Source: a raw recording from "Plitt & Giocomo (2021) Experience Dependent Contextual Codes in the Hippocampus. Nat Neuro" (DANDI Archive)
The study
Head-fixed mice run virtual linear tracks whose appearance blends between two extremes (morph 0 and 1) during two-photon imaging of hippocampal CA1. Groups differ in which morphs they saw in training; the authors ask how prior experience shapes CA1 representation of position and context.

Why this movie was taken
It is one excerpt of many sessions, not chosen for its content. Awake female mouse R4 (CaMKII-cre), 'rare morph' group, trained largely on the extremes. Excitatory neurons of the CA1 pyramidal layer express GCaMP6f (AAV1-CAG-FLEX), brighter when calcium rises. Left: fluorescence. Right: same field, rise above each pixel's clip median divided by local noise; active cells are bright spots, fine speckle is noise. 140 frames, 0-44.95 s, about 0.32 s apart; each averages 5 raw frames (15.46/s), with 2x2 binning, rigid alignment and smoothing over neighbouring frames, so fast events are blurred. Scale not recorded. Laps: 87 (morph 0) to 0.6 s; 88 (0.75) 2.8-21.2 s; 89 (0) 23.3-37.9 s; 90 (0.75) from 40.0 s. Rewards 14.2 s (350 cm), 32.3 s (285 cm). Licking 9.6-16.1, 28.3-33.4, 44.4-44.8 s. Slowest running (2-s means): 7 cm/s at 14-16 s.

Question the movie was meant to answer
Which cells brighten, when and where, and does this relate to track position, morph, running or reward?

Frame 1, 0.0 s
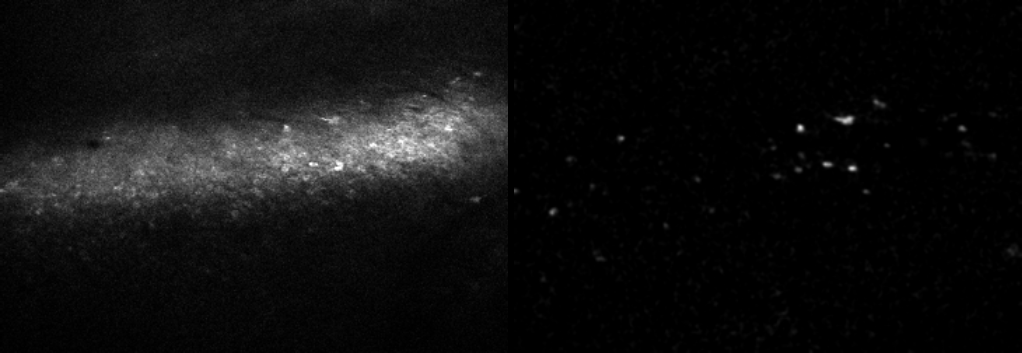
CA1 pyramidal neurons, packed into the oblique band crossing this field, are caught near the end of lap 87 in the morph 0 environment, with only a small fraction strongly active. The darker zones flanking the band are probably the neighbouring strata, which contain mostly processes and few cell bodies.

These excitatory cells integrate input from CA3 and entorhinal cortex. In other work, many fire bursts only in particular places (place fields), and many change their firing when the context changes. Spikes open voltage-gated calcium channels, and GCaMP6f brightens as calcium binds, then dims over several hundred milliseconds, so the signal trails the spiking. The coming laps alternate morph 0.75 with morph 0, testing whether a mouse trained largely on the extremes reuses or replaces its active set.

Right now, about half a dozen compact, soma-sized sites stand well above their own medians, mostly in the brighter half of the layer, with several weaker ones elsewhere. One elongated signal near the layer's edge could be a soma with its proximal dendrite, or two adjoining cells. These cells may have fields near the track's end, but one frame cannot separate position from running or spontaneous bursting; recurrence at the end of later laps would support place coding. No licking or reward is recorded now.

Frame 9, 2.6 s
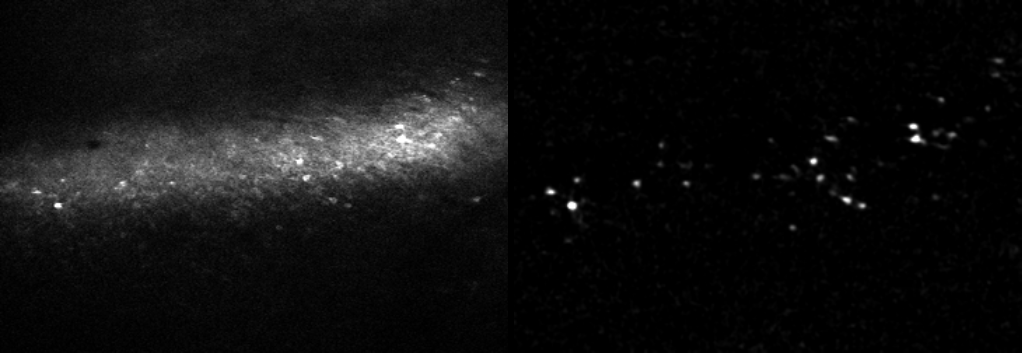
CA1 replaces almost its whole active set within about two seconds as lap 87 ends and the mouse passes through the gap before lap 88. The handover is staggered. Two of the early cells stay bright until about 1.6 s and then dim. Two dim-end cells, one low in the layer and one further along its lower edge, flare only briefly, peaking near 1.0 s. A cell in the brightest stretch of the layer starts rising near 1.0 s. An immediate neighbour joins it by 2.3 s, along with two cells along the layer's lower edge, and then a strong cell at the dimmer end of the layer.

Staggered onsets suggest cells recruited in sequence, as with successive place fields, rather than one network-wide burst. Because lap 88 has not yet begun, these cells are probably not responding to morph 0.75. They may encode the track's end, the gap or the approach to the start, and recurrence around laps 89 and 90 would test this. Running never stopped, and no licking or reward is recorded here. The earlier elongated signal shrank to one compact spot, which favours two adjoining sources.

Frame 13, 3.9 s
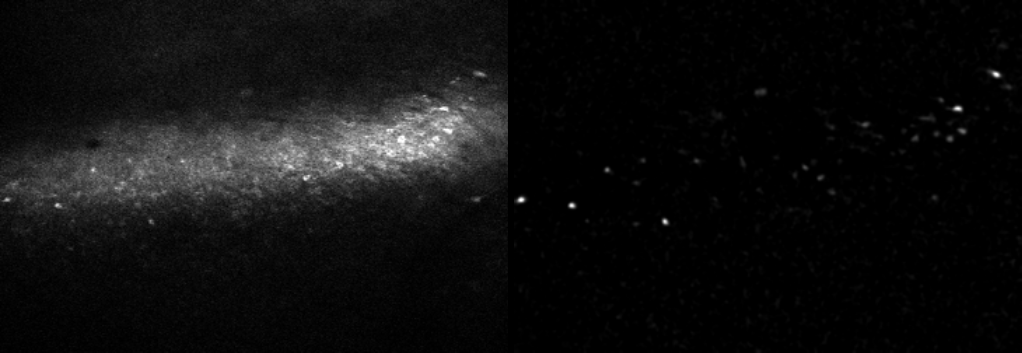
CA1 retires the ensemble from the gap as lap 88 begins and recruits a smaller new one, so strongly active cells fall from about a dozen to four or five. The neighbouring pair in the brightest stretch fades over about a second. In mid-layer, one cell dims while the cell beside it peaks at 2.9-3.2 s, then fades too. These declines fit GCaMP6f releasing calcium after spiking stopped, probably near lap onset; the strong cell at the dim end fades more slowly.

The newcomers are again staggered. A cell with a short tail, perhaps its proximal dendrite, brightens at the upper edge from 2.9 s and stays bright. Another nearby follows at 3.6-3.9 s, as do two toward the dim end, one along the lower edge.

This resembles a sequence of fields at the track's start, but position and morph 0.75 are still confounded. Reuse early in both laps 89 and 90 would favour position; reuse only in lap 90 would favour context.

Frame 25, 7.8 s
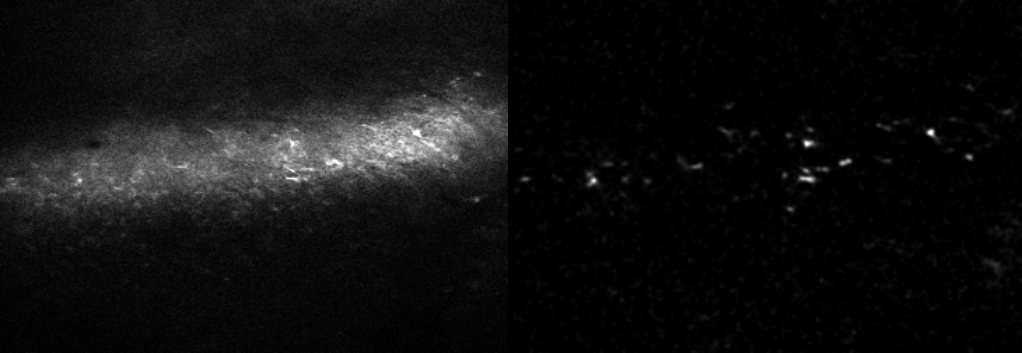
CA1 hands activity from one small group to the next as the mouse runs further into lap 88, and most cells that marked the lap's start fall silent. The tailed cell at the upper edge and those toward the dim end fade by about 5.2 s. A mid-layer cell peaks at 4.5-5.2 s, then a dim-end cell at 5.2-5.8 s, while a cluster in the brightest stretch is active until about 6.5 s. A lower cell peaks near 7.1 s, and by 7.8 s a mid-layer group and another tailed cell have taken over.

Most signals last only one or two seconds, as expected if the mouse crosses successive place fields. Consecutive cells lie scattered through the layer, so anatomical order does not follow firing order. The near-simultaneous cluster could be overlapping fields or a brief shared burst, though several elongated signals could be dendrites or residual brain motion.

Licking has not begun, so neither licking nor reward drives this turnover; position and morph remain confounded.

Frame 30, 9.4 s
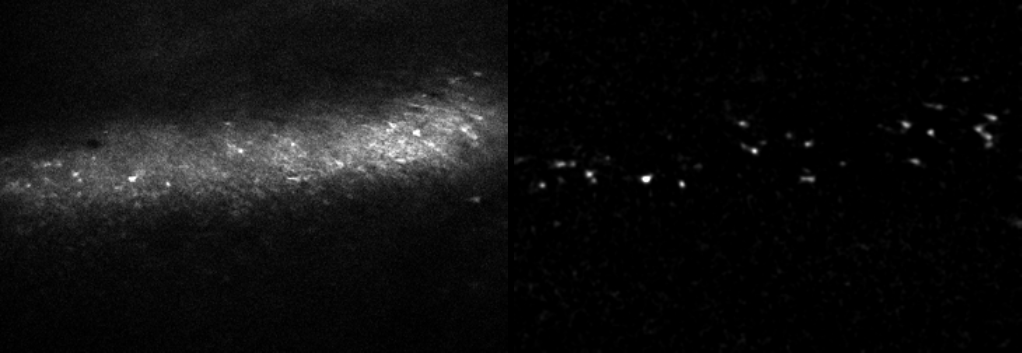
CA1 keeps passing activity between small groups of cells as the mouse advances through lap 88, with handovers now under way along the whole layer. The mid-layer group is retiring: its flat, strong signal along the lower edge peaks at 8.1-8.4 s and fades by 9.4 s. In the brightest stretch, one cell dims gradually after 8.1 s while its tailed neighbour rises from 8.4 s, peaks at 8.7-9.1 s, then weakens. Toward the dim end, one cell peaks at 8.1-8.4 s as the next climbs and stays strong to 9.4 s, when a third appears. A cluster at the far bright end and two mid-layer cells join late.

Neighbours rising and falling at different times argue against brain motion as the main cause and fit overlapping place fields, with slow GCaMP6f decay stretching the overlap. The tail brightens along with its round body, so it is probably a proximal dendrite.

Licking starts just after this, at 9.6 s, so the latest recruits could encode position or anticipation of reward. Recurrence before licking on lap 89 cannot separate these; activity at that place without licking would.

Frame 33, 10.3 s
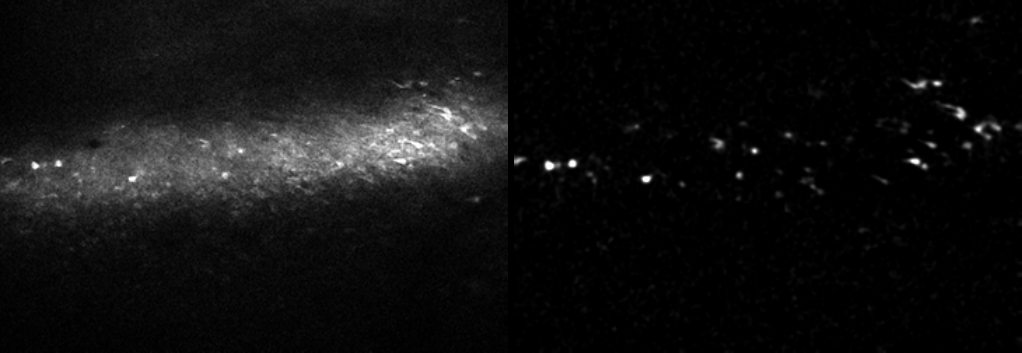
CA1 brings in a new group of cells as anticipatory licking begins at 9.6 s, well before the reward at 14.2 s. Two neighbours at the dim end, faint at 9.4 s, become strong by 10.0 s, and a cell low in the brightest stretch does so by 9.7 s. Around them, a round cell in the brightest stretch and two toward the dim end fade, while one dim-end cell and the far bright-end cluster stay active.

Because those first rises were already visible before licking, and GCaMP6f lags spiking, the licks probably did not trigger them, although smoothing blurs onset by about a frame. Later recruits, including a hook-shaped cell with a trailing process and two sources above the layer's upper edge, clearly strengthen at 10.0-10.3 s, so licking, reward expectation and position all remain possible. In other work, some CA1 cells track reward approach. Lap 89's reward comes at a different position, which may help separate reward approach from place, though morph changes too.

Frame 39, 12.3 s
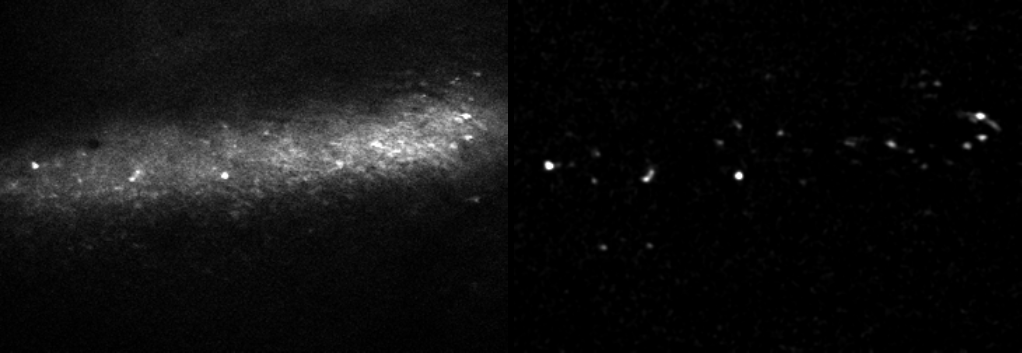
CA1 keeps turning over its active set during licking, and the ensemble thins as older cells drop out faster than new ones join. The hook-shaped cell and the one low in the brightest stretch fade by about 11.3 s, one of the dim-end neighbours by about 11.6 s, and the two sources above the layer's upper edge by 12.3 s. Cells at the far bright end take over from 11.0 s and peak around 11.3-12.0 s. Because licking continues throughout, it cannot by itself explain these brief signals; successive fields on the approach fit better.

Three cells behave differently. The other dim-end neighbour has stayed strong since 10.0 s, and a mid-layer cell, weak at 10.3 s, is strong by 11.0 s and remains so. A third, between the dim end and mid-layer, has been strong since about 8.4 s and is only now weakening. They may have broad fields or signal reward approach. Recorded running has also roughly halved, from 36 to 19 cm/s, which would stretch any place-driven signal. Whether they persist past the reward at 14.2 s will help separate anticipation from consumption, but not from place.

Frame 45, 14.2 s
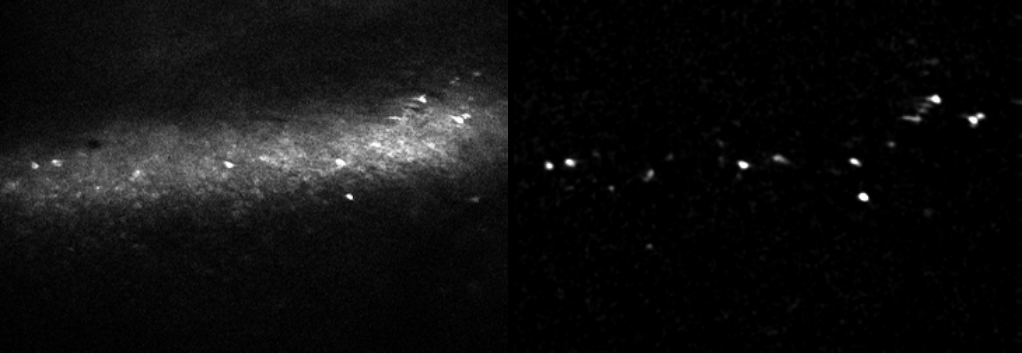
CA1 brings in another group over the last two seconds before reward, so these cells cannot be responding to its delivery at 14.2 s. In the brightest stretch, a tailed cell rises from 12.6 s, peaks around 12.9-13.6 s and then weakens. At the far bright end, a close neighbour joins the cell already active there by 12.9 s. An upper-edge cell becomes strong by 13.3 s, followed at 13.6 s by a cell below the layer, a mid-layer cell and a dim-end source. That source lies at or right beside the dim-end neighbour that had faded by about 11.6 s, so it may be a second bout in one cell rather than a new recruit. Streaks beside the upper-edge cell strengthen later and may be processes or other cells.

The mid-layer cell that had seemed sustained fades from 12.6 s and is gone by 14.2 s, replaced by its neighbour, so it does not signal expectation throughout the approach. The persistent dim-end cell dips near 13.6 s but stays active.

Staggered entry during continuous licking still fits successive fields, though reward proximity and slowing remain possible. Slower running should now prolong any place-driven activity.

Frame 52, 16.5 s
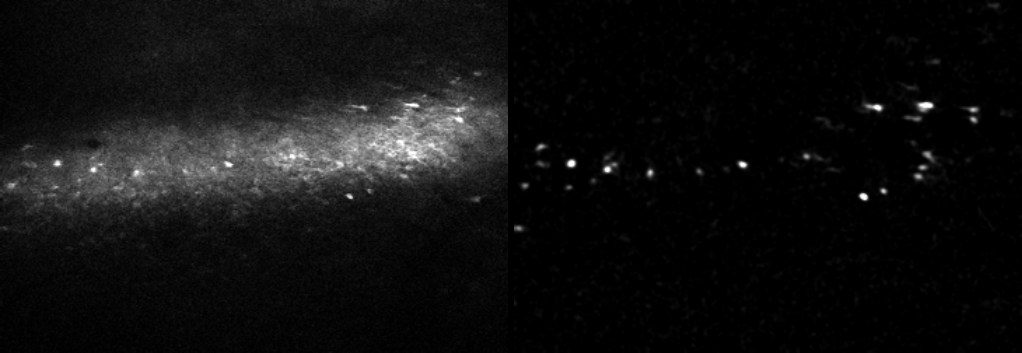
CA1 shows no layer-wide surge at reward. Turnover continues but recruits few new cells until about 15.5 s, while the mouse runs slowest and licks. One recruit is timed closely to delivery: a cell at the far dim end, dark at 14.2 s, is rising by 14.6 s, peaks at 14.9-15.2 s and has weakened by 15.8 s. It could respond to reward or consumption, or have a field there; one pass cannot tell.

The upper-edge cell and a cell in the brightest stretch fade by 15.5 s, as does the dim-end cell that had persisted since 10.0 s, while the source beside it dips briefly and then stays strong. The cell below the layer also stays strong to 16.2 s, then weakens. Because both were active before reward, lingering in a place field explains them at least as well as consumption. The mid-layer cell dims by 15.5 s and recovers by about 16.2 s, probably a second burst rather than one long field crossing.

Recruitment then picks up: an elongated upper-edge source strengthens by 15.8 s and a dim-end cell by about 16 s. A neighbouring streak outlasts the upper-edge cell and brightens as that cell fades, so it is probably a separate cell. By 16.5 s, several sources in the brightest stretch and at the dim end join, just after licking stops at 16.1 s. Probable acceleration into new fields, or the end of consumption, could drive this.

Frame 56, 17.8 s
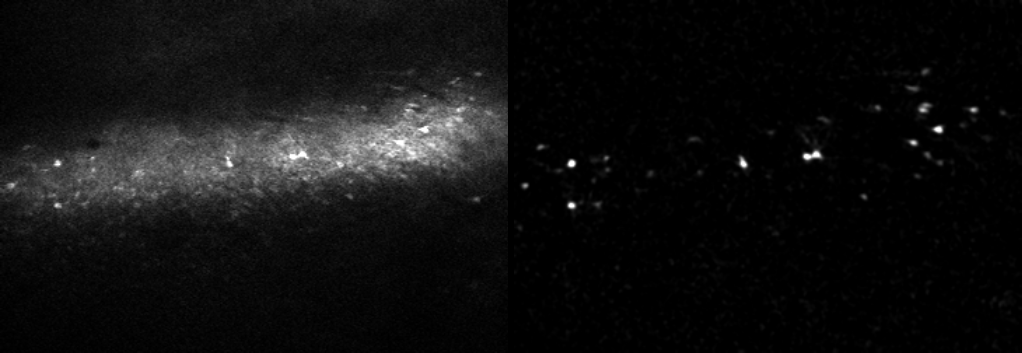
CA1 keeps exchanging cells after licking ends, and the group recruited around 15.8-16.8 s is already retiring. The cell below the layer and its smaller companion fade. At the upper edge, the elongated source dims from 16.8 s. A second source joins beside the streak and both weaken by 17.8 s, as do several dim-end cells.

Replacements enter in order. In the brightest stretch, a low cell peaks around 16.8-17.1 s, a higher one at 17.1-17.5 s, and a third is strong by 17.8 s. A mid-layer cell becomes strong by 16.8 s, then its immediate neighbour joins at 17.5-17.8 s along with faint branching processes, probably its dendrites. A dim-end cell also appears by 17.8 s, at the same site as the strong dim-end cell of the gap before lap 88. If it is one cell, it joins two ensembles far apart on the route, as a cell with two fields would.

These staggered entries, some over a second after the last lick, fit fields crossed on the way out better than one response to the end of consumption. The dim-end source that stayed on through reward is still strong, so its activity does not require licking; a broad field or repeated bursts remain possible.

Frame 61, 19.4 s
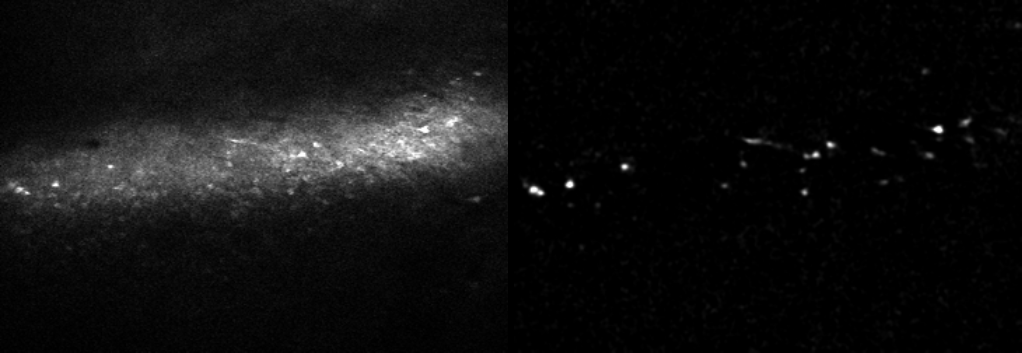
CA1 completes another handover late in lap 88, clearest at the dim end, where one small group of neighbours replaces another in about a second. The long-persistent dim-end cell and the other strong cell there dim from 18.4-18.8 s and are nearly gone by 19.4 s. Between and beside them, a low cell is strong by 18.8 s, another follows by 19.1 s, and the low cell's immediate neighbour and one further along by 19.4 s.

The persistent cell thus outlasts licking by about two seconds yet falls silent before the lap ends. This weakens a consumption signal and fits a broad field or repeated bursts, perhaps stretched by slow running.

Mid-layer, one cell fades by 19.1 s and one of the neighbouring pair by about 18.4 s. A long, thin process lights up from 18.8 s, probably a dendrite of a cell outside this plane. At the upper edge, a round source and its thin process peak together at 18.4 s, suggesting one cell. One cell in the brightest stretch stays strong throughout, so field durations probably differ.

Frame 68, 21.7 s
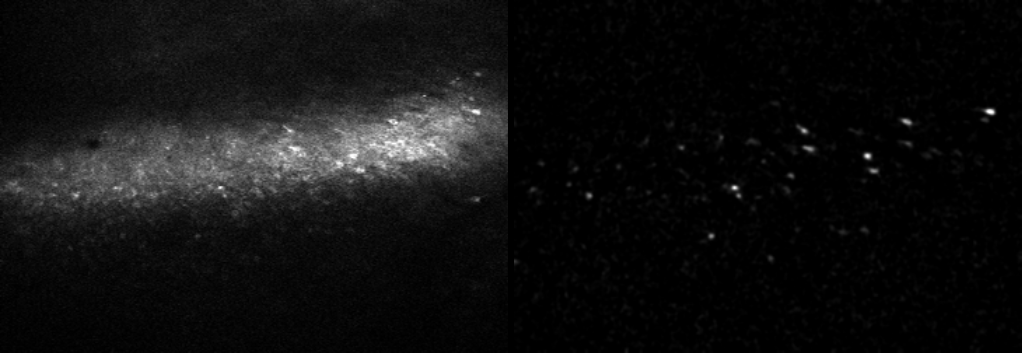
CA1 retires its late-lap ensemble before lap 88 ends at 21.2 s, and the replacement cells start rising before the boundary too. The dim-end group weakens sharply by 20.7 s and is nearly gone by 21.3 s. The mid-layer cells and the long-lasting cell in the brightest stretch also fade between 20.0 and 20.7 s, and the thin process by about 21.0 s.

Two elongated mid-layer sources take over by 20.7 s. A cell in the brightest stretch strengthens at 21.0-21.3 s, and its immediate neighbour joins by 21.7 s. Far bright-end neighbours hand off in steps, ending in a strong new cell at 21.7 s, while a lower-edge cell builds from 21.0 s.

Rises before 21.2 s cannot be responses to leaving the track; fields near its end are likelier. These are not the cells that marked the end of lap 87. The new neighbouring pair lies several cell widths from the pair seen then, and the strong sites of 0-2 s stay dark. CA1 thus ends a morph 0.75 lap with a different ensemble from the one that ended a morph 0 lap, as remapping between contexts would predict, though one lap of each cannot exclude drift.

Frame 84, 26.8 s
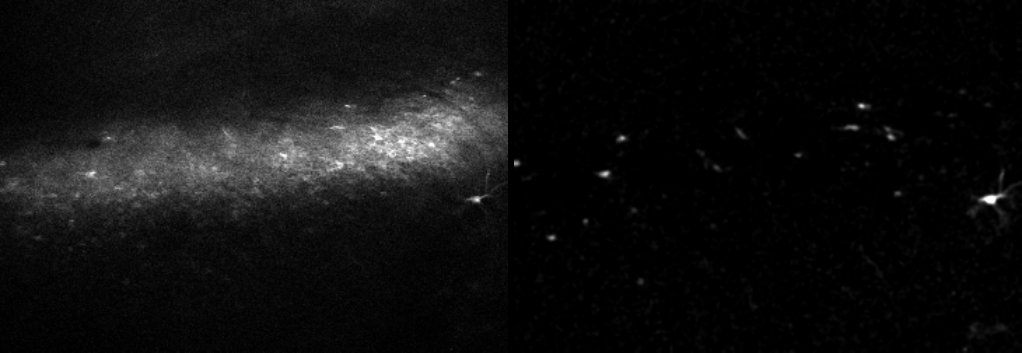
CA1 runs a gap ensemble that differs from the one before lap 88, then thins as lap 89 (morph 0) begins. The first cell in the brightest stretch fades by 22.6 s as its lower neighbour becomes strong and an elongated source joins, alongside a strong dim-end cell. All persist to about 23.3 s and are gone by 24.3 s. The arrangement looks similar to the earlier gap, but the sites differ and the two patterns are uncorrelated; the earlier gap's dim-end cell is only faint beside the new one. There is thus no sign of a single gap code: the gap ensemble depends on the lap just run, the lap about to start, or both.

Few, mostly weak cells follow until a curved upper-edge source appears by 25.9 s. Almost none of early lap 88's cells return, apart from a weak lower-edge cell near the start. Running is about as fast as early on lap 88, so speed is an unlikely cause and a change of context a better one.

By 26.8 s, a multipolar cell below the layer, barely above its median at 25.9 s, fills its soma and radiating processes with calcium. It may be a displaced pyramidal cell firing a strong burst, its spikes spreading into the dendrites; an off-target interneuron or an astrocyte remains possible. Licking has not begun, so it cannot be the trigger.

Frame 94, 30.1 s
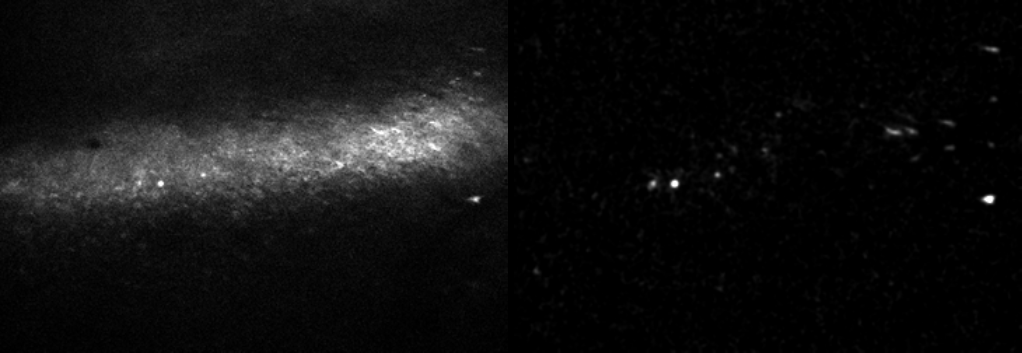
CA1 continues its turnover as licking starts at 28.3 s, and the layer shows no shared burst at that moment. The multipolar cell peaks around 27.5-27.8 s, before licking. Its processes lose most of their signal by 28.5 s, when the soma is still near its peak; the soma then falls to about half by 29.5 s and about a third by 30.1 s. Thin dendrites, with more membrane per volume, probably clear calcium faster than the soma. This fits a neuron recovering from a strong burst and makes an astrocyte less likely, but does not settle the cell type.

Elsewhere, the dim-end cells and two brief recruits in the brightest stretch fade by 28.5 s. An elongated source well above the layer appears at 27.5 s, stays strong to 29.4 s, then weakens; because it precedes licking, licks cannot have started it. Two neighbours on the lower edge toward the dim end, barely visible at 29.4 s, become clear by 30.1 s, one very strongly. These late recruits could signal place or approach to the reward at 32.3 s.

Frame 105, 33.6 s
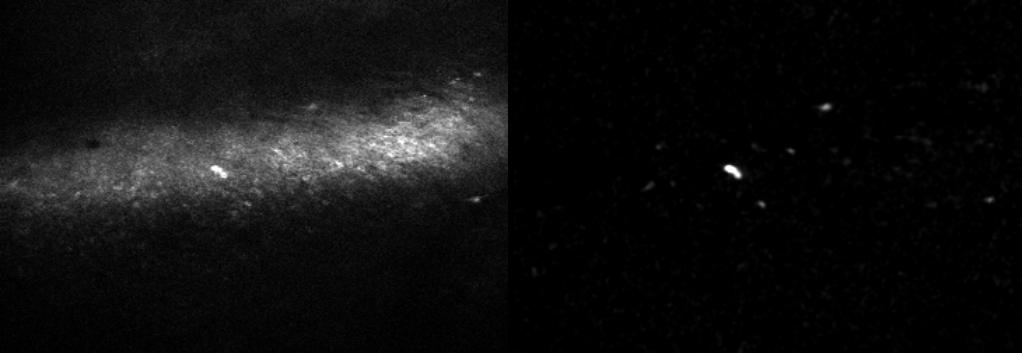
CA1 recruits a broad group just before reward and then drops most of it within about a second of delivery at 32.3 s. The recruitment runs in order: the strong lower-edge cell fades from 31.4 s as its neighbour toward mid-layer peaks around 30.7-31.7 s, with the next cell along joining at 31.4 s. By 31.7 s, cells are active from the dim end to the far bright end. Two tailed cells, one mid-layer and one at the upper edge, are already rising then, so reward did not start them, although they peak close to it.

By 33.0 s few remain. The exception is a mid-layer source that intensifies sharply from 32.3-32.7 s, at or right beside the cell that joined at 31.4 s; it remains a candidate for reward-related firing. An adjoining source extends it by 33.6 s. That one sits at the site of the mid-layer cell that fired at about 270-335 cm on lap 88's approach, ending before that reward, and the mouse is again at about 290 cm. A field shared across morphs explains it better than reward. The far dim-end cell that flared after lap 88's reward stays dark. Sparse recruitment followed that reward too, hinting at a shared post-reward lull.

The multipolar cell nears its median, completing a slow decay through continuous licking.

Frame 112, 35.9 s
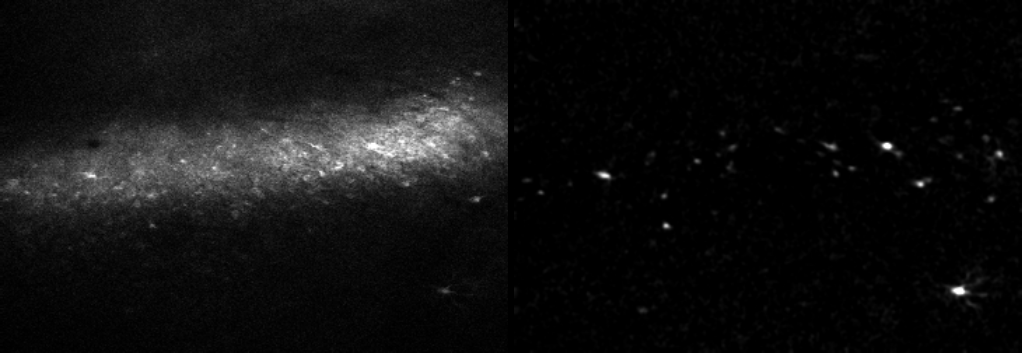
CA1 emerges from its post-reward lull and rebuilds a broad active set as licking, which ended at 33.4 s, gives way to the run to the lap's end. Few cells are active until 34.3 s, but by 34.9 s they span the layer. On lap 88 recruitment resumed just before licking stopped, so lick offset is probably not the shared trigger. Faster running into new fields could be: recorded speed rises from 15 to 42 cm/s here. The strong mid-layer pair outlasts licking by about a second, then dims from 34.3 s and is weak by 35.2 s.

The newcomers again turn over in steps. In the brightest stretch, one of two neighbours fades while the other strengthens to 35.9 s; a dim-end cell enters last.

A second multipolar cell, much farther below the layer than the one that burst near 27 s, bursts from 34.9 s. Its soma and branching processes are both still bright at 35.9 s, while the first cell shows only a faint residue. Two deep cells, each filling its dendrites once, could each have a single place field on this lap; in the second, the burst begins after licking ends and not at reward.

